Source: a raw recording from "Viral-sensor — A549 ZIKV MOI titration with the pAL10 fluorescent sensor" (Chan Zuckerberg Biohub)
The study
Live A549 human lung adenocarcinoma cells carrying a fluorescent Zika-virus sensor were filmed on a Dragonfly confocal, uninfected or infected at MOI 0.2, 1 or 5 (one well per condition, 16 fields each). Fields of one well may overlap, so they are not independent replicates.

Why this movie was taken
It is one field of the MOI 0.2 well, the lowest dose, in a collection made to follow the sensor over time across doses; it was not chosen for what it shows. Left: pAL10 sensor fluorescence (GFP, white). Right: label-free phase of the same field, one plane. From general knowledge, not the record, such sensors are anchored in the endoplasmic reticulum and move into the nucleus once cut by the viral protease. There are 100 frames, 30 min apart, 0 to 49.5 h after the first frame; time since infection is not recorded. Scale 0.412 µm per pixel. Fluorescence is a projection that may not span the whole cell depth, shown at gamma 0.7 with fixed contrast; the brightest parts can saturate. Bleaching, drift and focus are uncorrected.

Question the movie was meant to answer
At MOI 0.2, does the sensor's location or brightness change in individual cells, when and in how many, and does cell appearance in phase change?

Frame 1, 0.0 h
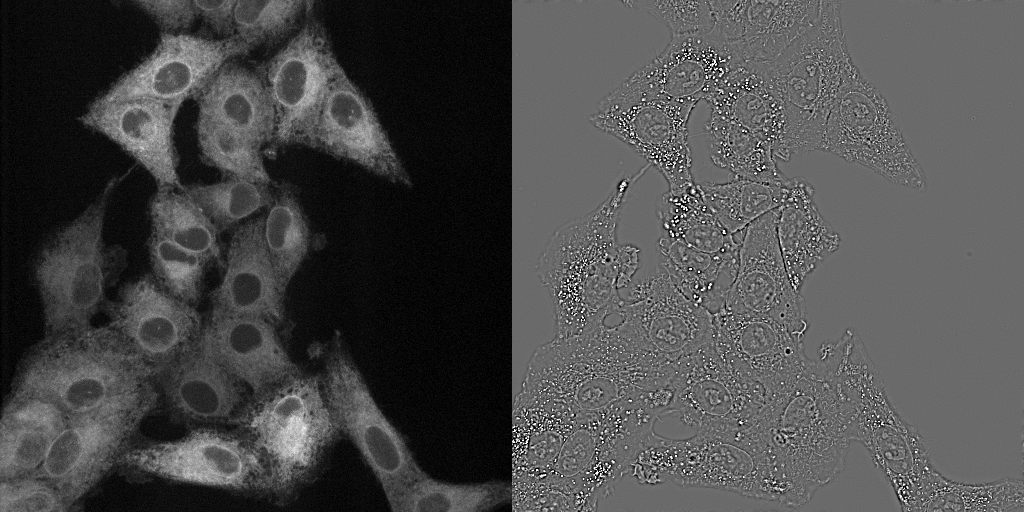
These A549 lung epithelial cells make a GFP sensor that is probably tethered in the endoplasmic reticulum (ER), the membrane on which Zika virus translates its polyprotein and builds its replication sites. In sensors of this type, the viral protease NS2B-NS3 cuts the tether and the freed GFP enters the nucleus, so a nucleus brighter than its cytoplasm would report active viral protein. At MOI 0.2 most cells should escape the first round of infection, so later conversions could come from spread.

At this first time point the sensor appears uncut in nearly every cell: it fills a reticular cytoplasm, outlines the nuclear envelope, which is continuous with the ER, and leaves the nuclear interior darker. Brightness differs between neighbours, probably through unequal expression. In one cell of the close-up, the sensor is concentrated in a dense mass against an indented nucleus, and a few others have smaller juxtanuclear patches. Zika is known to gather ER into such perinuclear factories, so this cell may already be infected, but high expression or crowded ER could look the same, and its nucleus has not filled.

In phase, the cells are spread and attached, with distinct nucleoli. Several are packed with refractile granules, perhaps lipid droplets or vesicles, which alone do not indicate infection.

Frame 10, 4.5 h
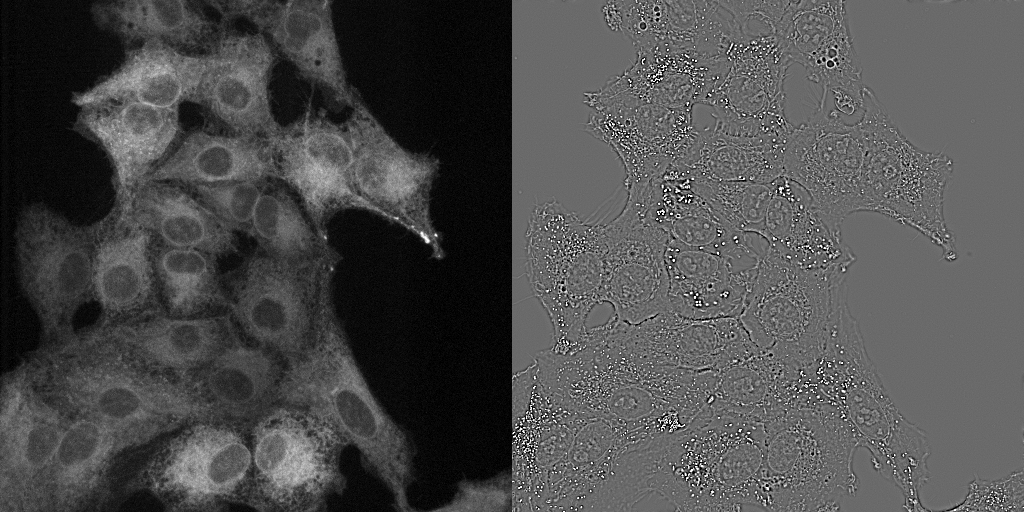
The cells are still moving and rearranging their contacts, with no convincing sign of sensor cleavage. Neighbours close the gaps in the upper group within about two hours, and the cell at the left margin joins the group by about 3 h. Sensor still marks the ER and nuclear envelope. Some nuclei look less dark around 1.5 and 4 h, but this comes and goes, so changing focus or overlying ER is more likely than GFP import.

The bright cell with the indented nucleus now has a rounder, still unfilled nucleus amid widespread reticular ER, which weakens the infection reading. One of the upper paired cells instead gathers ER beside its nucleus from 1 h onward as the pair shifts. That could be migration-related polarity or an early viral factory.

The pair's outer tip becomes bright, probably where membrane is compacted. Near the top edge, a cell carries large vacuoles from about 2 h, appearing as sensor-free holes. Zika can cause vacuolation, but so can stress or macropinocytosis.

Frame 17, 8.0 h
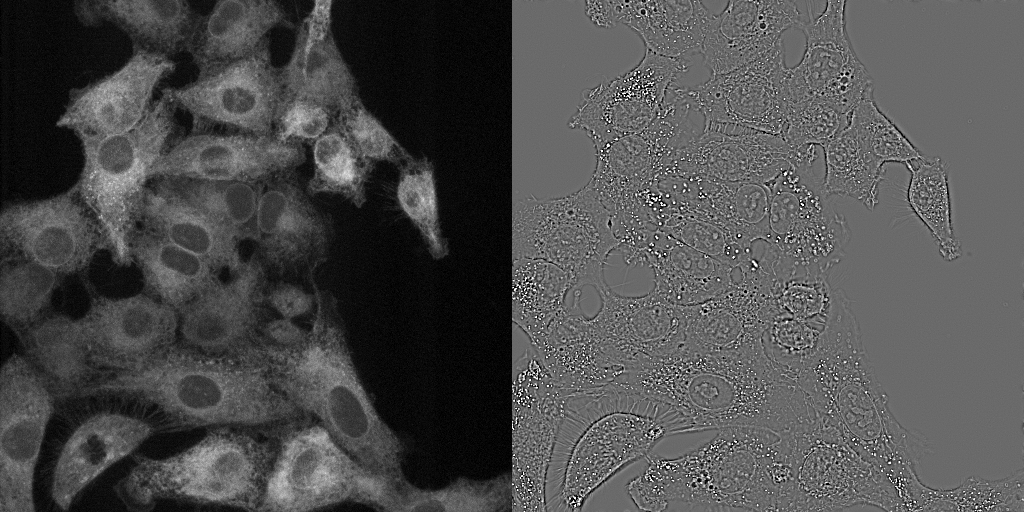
Several cells in this field are dividing, and no cell shows convincing sensor cleavage. The upper pair draws in: one cell rounds by 7 h with chromosomes as a dark, sensor-free mass, while its partner pulls back from a long, thin tail. By 7.5 h four small rounded daughters stand in their place, and by 8 h they are respreading. A third cell, at the colony's right side, shows condensed chromosomes at 7.5 h and two daughters at 8 h. At 8 h a fourth, at the lower left, has retracted onto fine fibres around irregular dark chromatin, so it is probably in early mitosis.

Mitotic nuclear envelope breakdown lets sensor-bearing membrane surround the chromosomes, so brightness there, or in compact new daughters, does not report protease. Elsewhere nuclei still exclude sensor.

The ER patch I raised as a possible viral factory dispersed by about 6 h before that cell divided, making polarity more likely, although division does not exclude infection.

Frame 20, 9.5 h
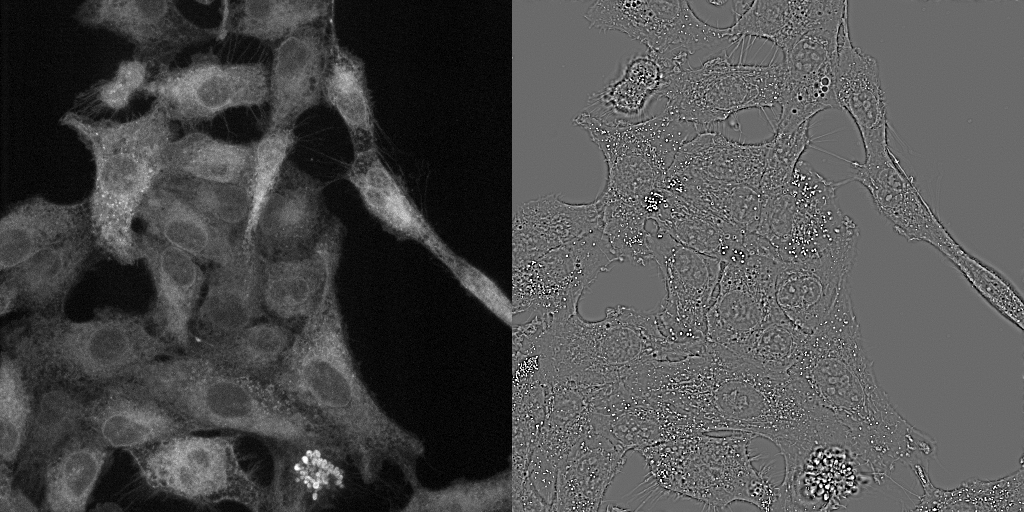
One cell at the lower edge dies, probably by apoptosis, while this field's recent divisions finish. Still spread at 8.5 h, that cell has rounded by 9 h, with blebs around an intact nuclear outline, and by 9.5 h it is a cluster of bright fragments. Its sensor brightens as the cytoplasm compacts. Zika can kill cells, but this one showed no clear nuclear filling beforehand, so spontaneous death, ER stress from high expression or light damage fit equally well.

The lower-left cell suspected to be in mitosis has produced two daughters by 8.5 h, confirming that reading. The right-side pair has respread with re-formed nuclei.

Of the upper pair's four daughters, three stretch into a chain along the open edge, the foremost led by a small lamella. The fourth returns over the colony. Their nuclei were still sensor-poor at 9 h, so their fainter contrast now probably reflects overlying ER in narrow, thick cells.

At the upper left, another cell has abruptly rounded into a lobed, refractile body; mitosis and early death remain possible.

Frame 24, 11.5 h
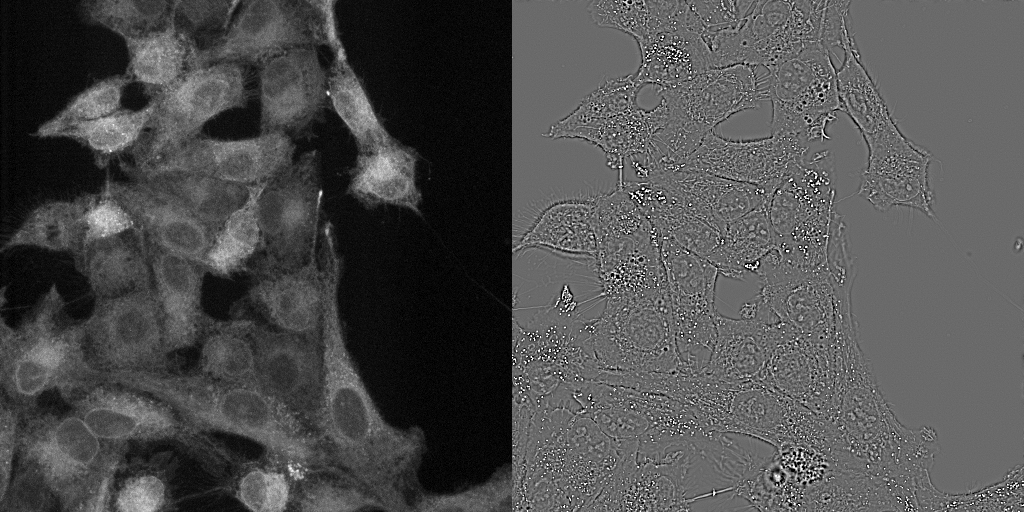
Division dominates this interval, and no cell shows convincing sensor cleavage. The lobed upper-left body was a dividing cell rather than a dying one: by 10 h it has become two daughters, one round and one already elongating. The granular cell below it follows quickly. Still spread at 10 h, it has rounded by 10.5 h between fans of retraction fibres, which probably preserve its attachment sites, and yields two well-separated daughters by 11 h. A third cell, at the lower edge, narrows around dark chromatin at 10 h and has split by 10.5 h; a thin, knobbed strand between its daughters at 11.5 h is probably a midbody bridge. Bright, poorly resolved nuclei in such compact daughters still do not report protease.

The chain breaks up as its lead cell leaves the field, drawing the link into a thread, while its follower shortens and spreads anew. The dead cell's sensor-bearing fragments dwindle, perhaps through GFP loss, dispersal or uptake by neighbours.

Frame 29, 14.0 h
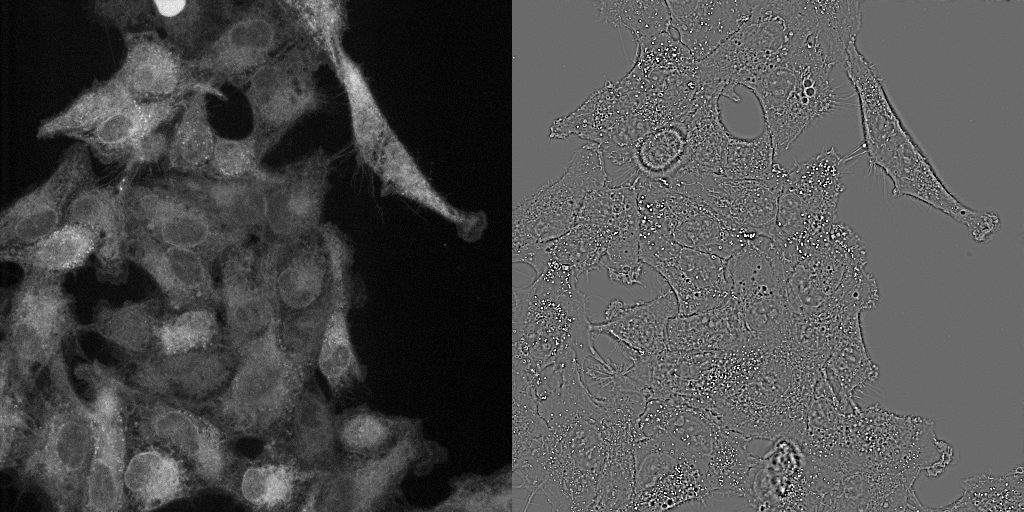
This lowest-dose culture keeps proliferating, and one cell at the top border is probably the first sensor conversion, though it is only partly in view. A smooth, evenly bright body with a rounded edge enters from 13 h and is still there at 14 h. It lies in a spread cell that phase shows as flat, with no rounded or refractile body there, and the sensor around it is dim. A nucleus filled with freed GFP fits this better than a dying or merely very bright cell. The border hides its history and its full outline, so I would not call it certain.

The cell beside the upper gap rounds by 12 h around dark, sensor-free chromatin, yields two daughters by 12.5 h, and their nuclear envelopes have re-formed by 14 h. Two dim cells deeper in the colony also produce daughter pairs, at about 12.5 and 13.5 h. The long edge cell loses its clear nucleus at 12.5 h and probably divides by 13 h without fully rounding first. Another cell, rounded at 14 h, is probably entering mitosis.

The trailing edge cell pulls free by 12 h, then stretches and regains contact by 14 h. Most other resolved nuclei still exclude sensor.

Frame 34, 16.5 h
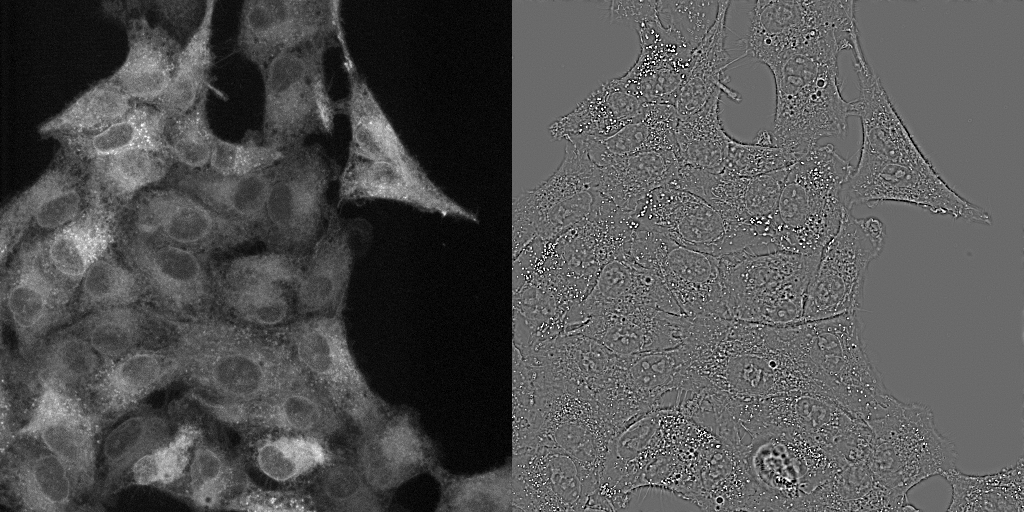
The colony is sealing its internal gaps by migration, and no newly resolved cell shows convincing sensor cleavage. Neighbours spread into the left-hand opening, which rounds to a smooth hole by 14.5 h and closes by about 16 h. A smaller lower gap also closes, while the upper one persists. The rounded hole suggests tension along its rim, perhaps an actin cable helping lamellae, but actin is not labelled.

The compact bright cell below that opening respreads and regains a clear nuclear outline. The bright edge cell broadens into a triangle containing two apparent nuclei, so it may be binucleate or two closely apposed cells. The cell rounded at 14 h is replaced by 14.5 h by two adjacent rounded bodies, which flatten by 15 h, so it probably divided.

Two cells, at the left and lower edge, keep dense ER beside darker, intact nuclei. An early viral factory or high expression could explain this. The filled body at the top border is last seen at 14.5 h and has left by 15 h, so its conversion stays probable rather than proven.

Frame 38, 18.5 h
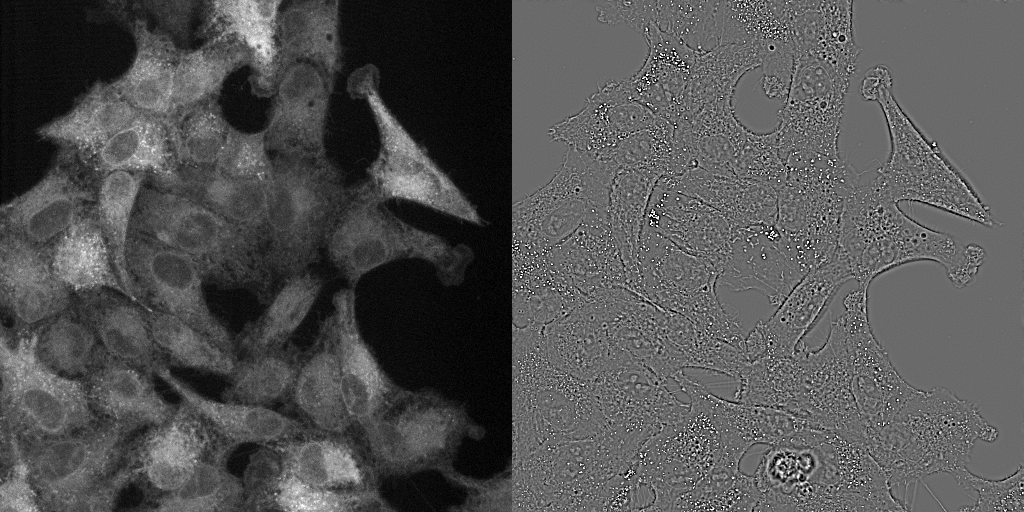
The sheet loosens again as cells break contacts and crawl, reversing the gap closure I described, and no resolved nucleus shows convincing GFP filling. A slit opens at mid-colony by 17 h, spanned by retraction fibres. It widens through 18 h as one bordering cell detaches, ruffles and becomes a narrow bridge. The edge cell beside it first reaches the bright triangular cell, then sends a lamella into open space. That triangular cell loses its long upper tether by 17.5 h, contracts, and builds a new lamella at the freed tip, as expected when release of a trailing attachment allows repolarisation.

Below the slit, the broad flat cell shrinks abruptly at 18 h, its sensor pattern mottled. Two smaller cells occupy its place at 18.5 h, so it probably divided, which may have helped enlarge the gap.

The left dense-ER cell now hides its nucleus, but its mesh-like texture favours overlying ER over import. A very bright cell entering from the top remains unresolved.

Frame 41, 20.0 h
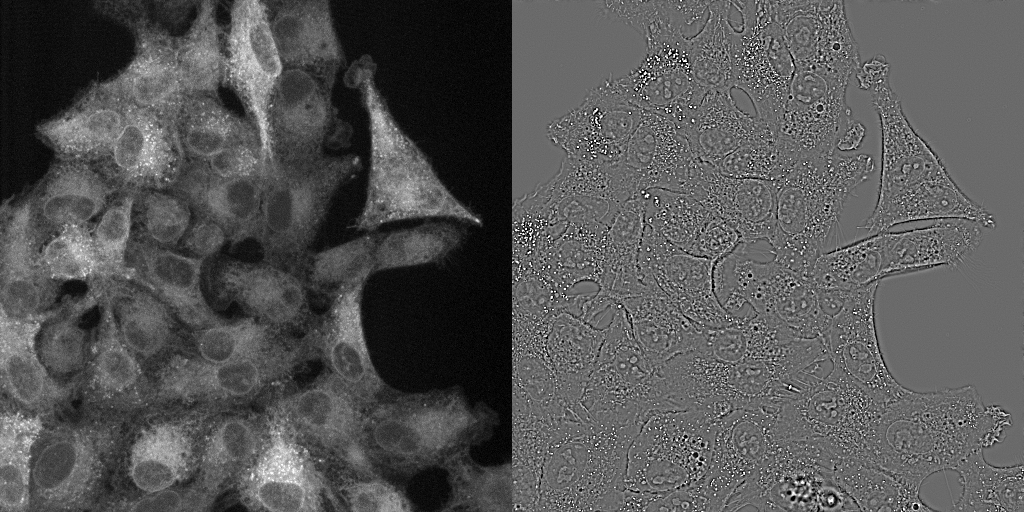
The colony is again closing its mid-sheet gap, and the one newly resolvable candidate argues against sensor cleavage. The very bright cell at the top has moved into view with a long tail. From 19 h its sensor outlines a clearly darker nucleus, so high expression explains its brightness. Its bright cytoplasm and dark nucleus are the reverse of the filled body seen at the border from 13 to 14.5 h, so it is probably a different cell and does not weaken that candidate.

The cell bridging the slit shortens by 19 h, then sends a broad, curved lamella across the gap by 19.5 h. The lamella's front is sensor-poor, probably because ER lags behind thin, actin-rich protrusions. Just above it, a cell has rounded around dark chromatin at 19.5 h and become two small daughters by 20 h.

At the open edge, the bright triangular cell retracts its upper tip onto fine fibres, then re-extends by 20 h. A neighbour below reaches the adjacent edge cell by 19.5 h, leaving a smooth concave margin consistent with tension.

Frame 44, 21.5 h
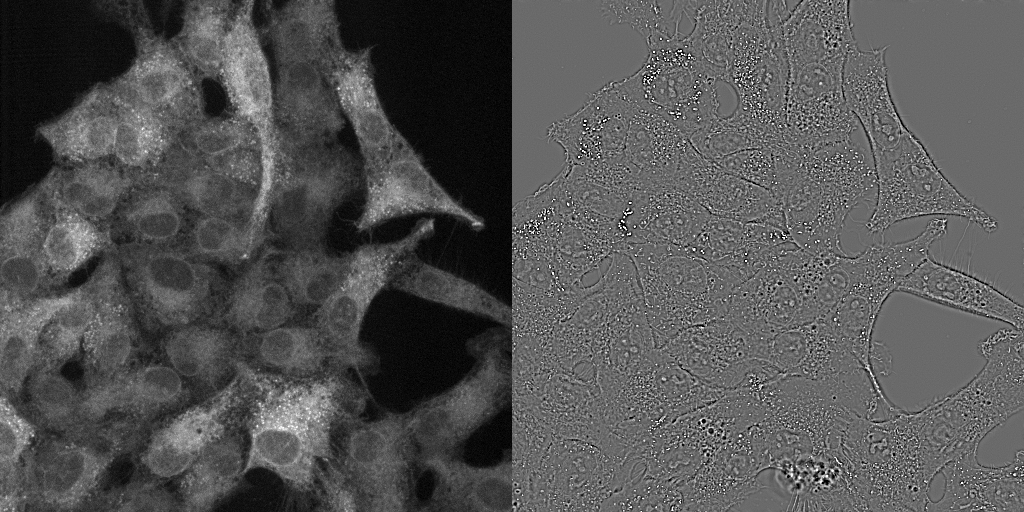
The colony seals its mid-sheet gap while the edge cells repolarise into the open space, and no resolved nucleus shows convincing GFP filling. The curved lamella has closed most of that gap by 20.5 h. A smaller hole opens beside the very bright upper cell by 21 h, as that cell draws out a longer tail; its less distinct nucleus could reflect overlying ER.

The finger-like edge cell sends a ruffling lamella outward at 20.5 h, swings away from the triangular cell, and stretches into a spindle by 21.5 h. Its speckled neighbour extends a protrusion toward the triangular cell by 21 h, while its lower attachment thins to a thread, as expected when traction shifts to a new front.

The triangular cell lengthens and shows two sensor-poor nuclei, still compatible with either one binucleate cell or two apposed cells. The bright lower-edge cell spreads its dense, punctate sensor across a broad cytoplasm around a clear nucleus, weakening my viral-factory suggestion.

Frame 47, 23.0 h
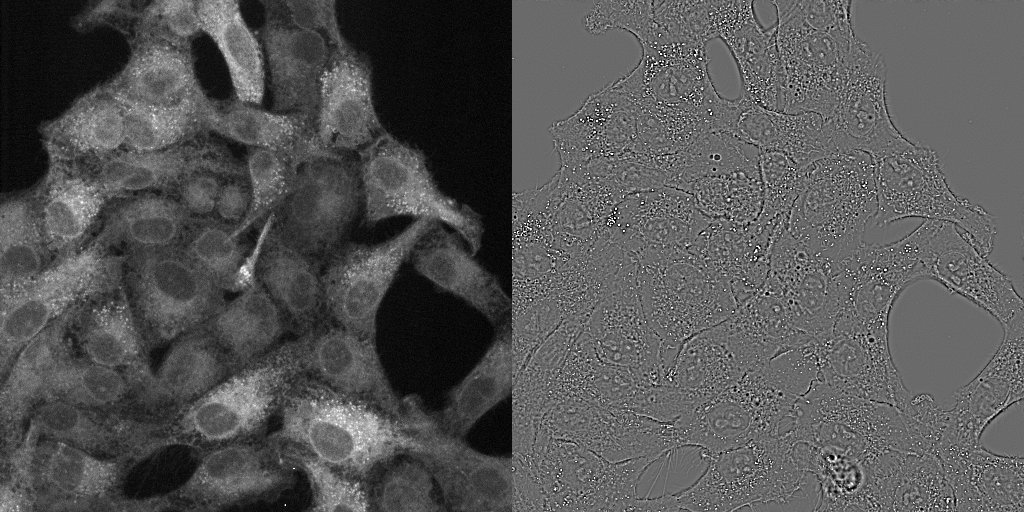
The sheet's cells keep migrating and dividing, and resolved nuclei still show no convincing GFP filling. A dim mid-colony cell has rounded by 22.5 h with two dark chromatin masses flanking sensor-bearing membrane, so it is probably in anaphase. By 23 h it has become two compact daughters.

The very bright upper cell shortens as its tail appears to break away from about 22 h. By 23 h a detached-looking strand ends in an intense knob, while the cell body is blunt-ended with a clear nucleus. Traction probably exceeded what the adherent tail could withstand; ER compacting in the remnant would explain the knob without protease.

The supposed binucleate triangular cell separates into two bodies with one nucleus each, favouring two apposed cells. The spindle-shaped edge cell shortens, ruffles toward this pair by 22 h, and joins it by 23 h.

Dark granular material over the lower sheet lacks matching GFP and is probably dead-cell debris; the bright cell beside it retains a sensor-poor nucleus.

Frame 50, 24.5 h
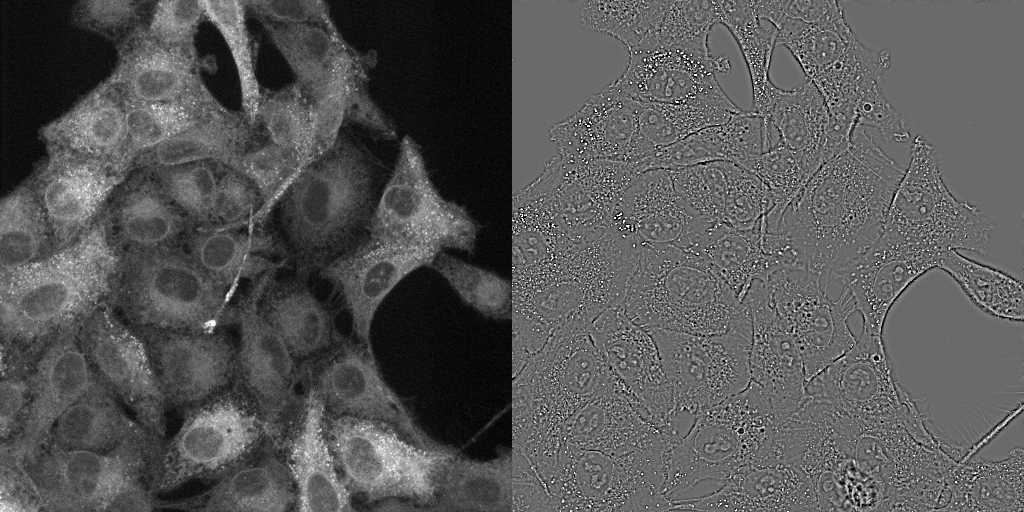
The edge cells let go of one another as the open space beside them enlarges, and resolved nuclei still exclude the sensor. The cell bridging the right-hand bay narrows from 23.5 h into a thin tether by 24.5 h, with fine fibres marking former adhesions. Smaller slits open behind the concave margin, probably because traction outpulls cell-cell contacts. The lower gap closes by 24 h.

The speckled upper edge cell stretches into a long diagonal ribbon reaching into the colony, and the recent mid-colony daughters respread with clear nuclear envelopes.

My suggestion that the bright cell's tail broke away is now doubtful: the strand lengthens, its knob moves farther from the cell body, and a phase line at 24.5 h appears to join them. It may be a stretched tail or a remnant dragged by neighbours.

One cell's nucleus darkens at 23.5 h, showing bright internal lines, perhaps nuclear-envelope folds; this is opposite to GFP import.

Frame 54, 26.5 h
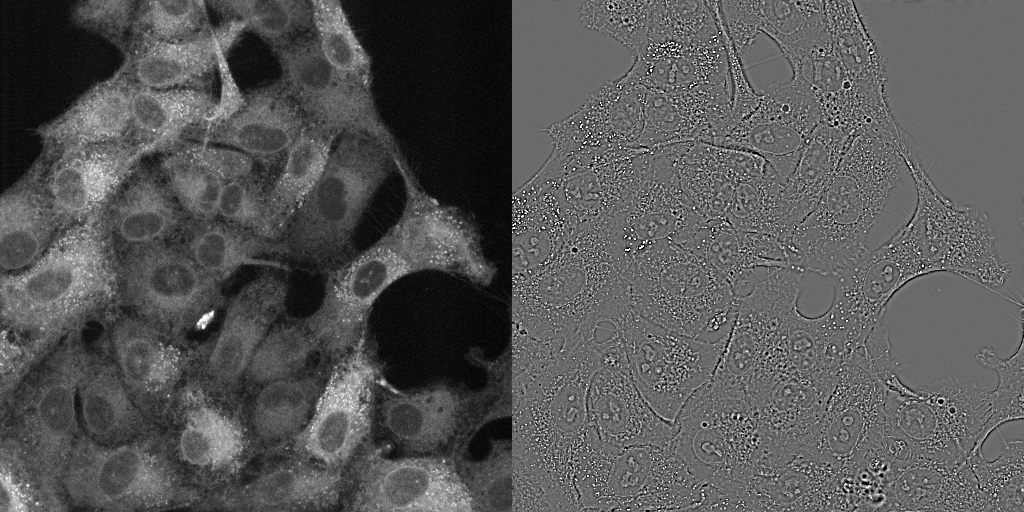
The sheet exchanges cells along its bay while resolved nuclei still exclude sensor. A bright, speckled cell pushes up to the bay's margin by 25.5 h. The dim cell lining that margin ruffles into open space, then by 26 h has rounded up lower down, trailing a thin strand. This looks like ordinary front-rear switching: a new lamella takes the load and the old attachment is drawn out. The cell bridging the bay thins its tether to fibres by 26 h, and new rounded gaps open in mid-colony.

The bright strand shortens from 25.5 h into an isolated compact body by 26.5 h, while the very bright upper cell splays a foot-like tip. This restores my reading of a severed tail, although another cell's fragment remains possible.

The nucleus with internal bright lines loses contrast at 25 h and regains it by 26.5 h, so folds or focus explain it. The paired cell's nucleus blurs without outshining its cytoplasm, favouring overlying ER.

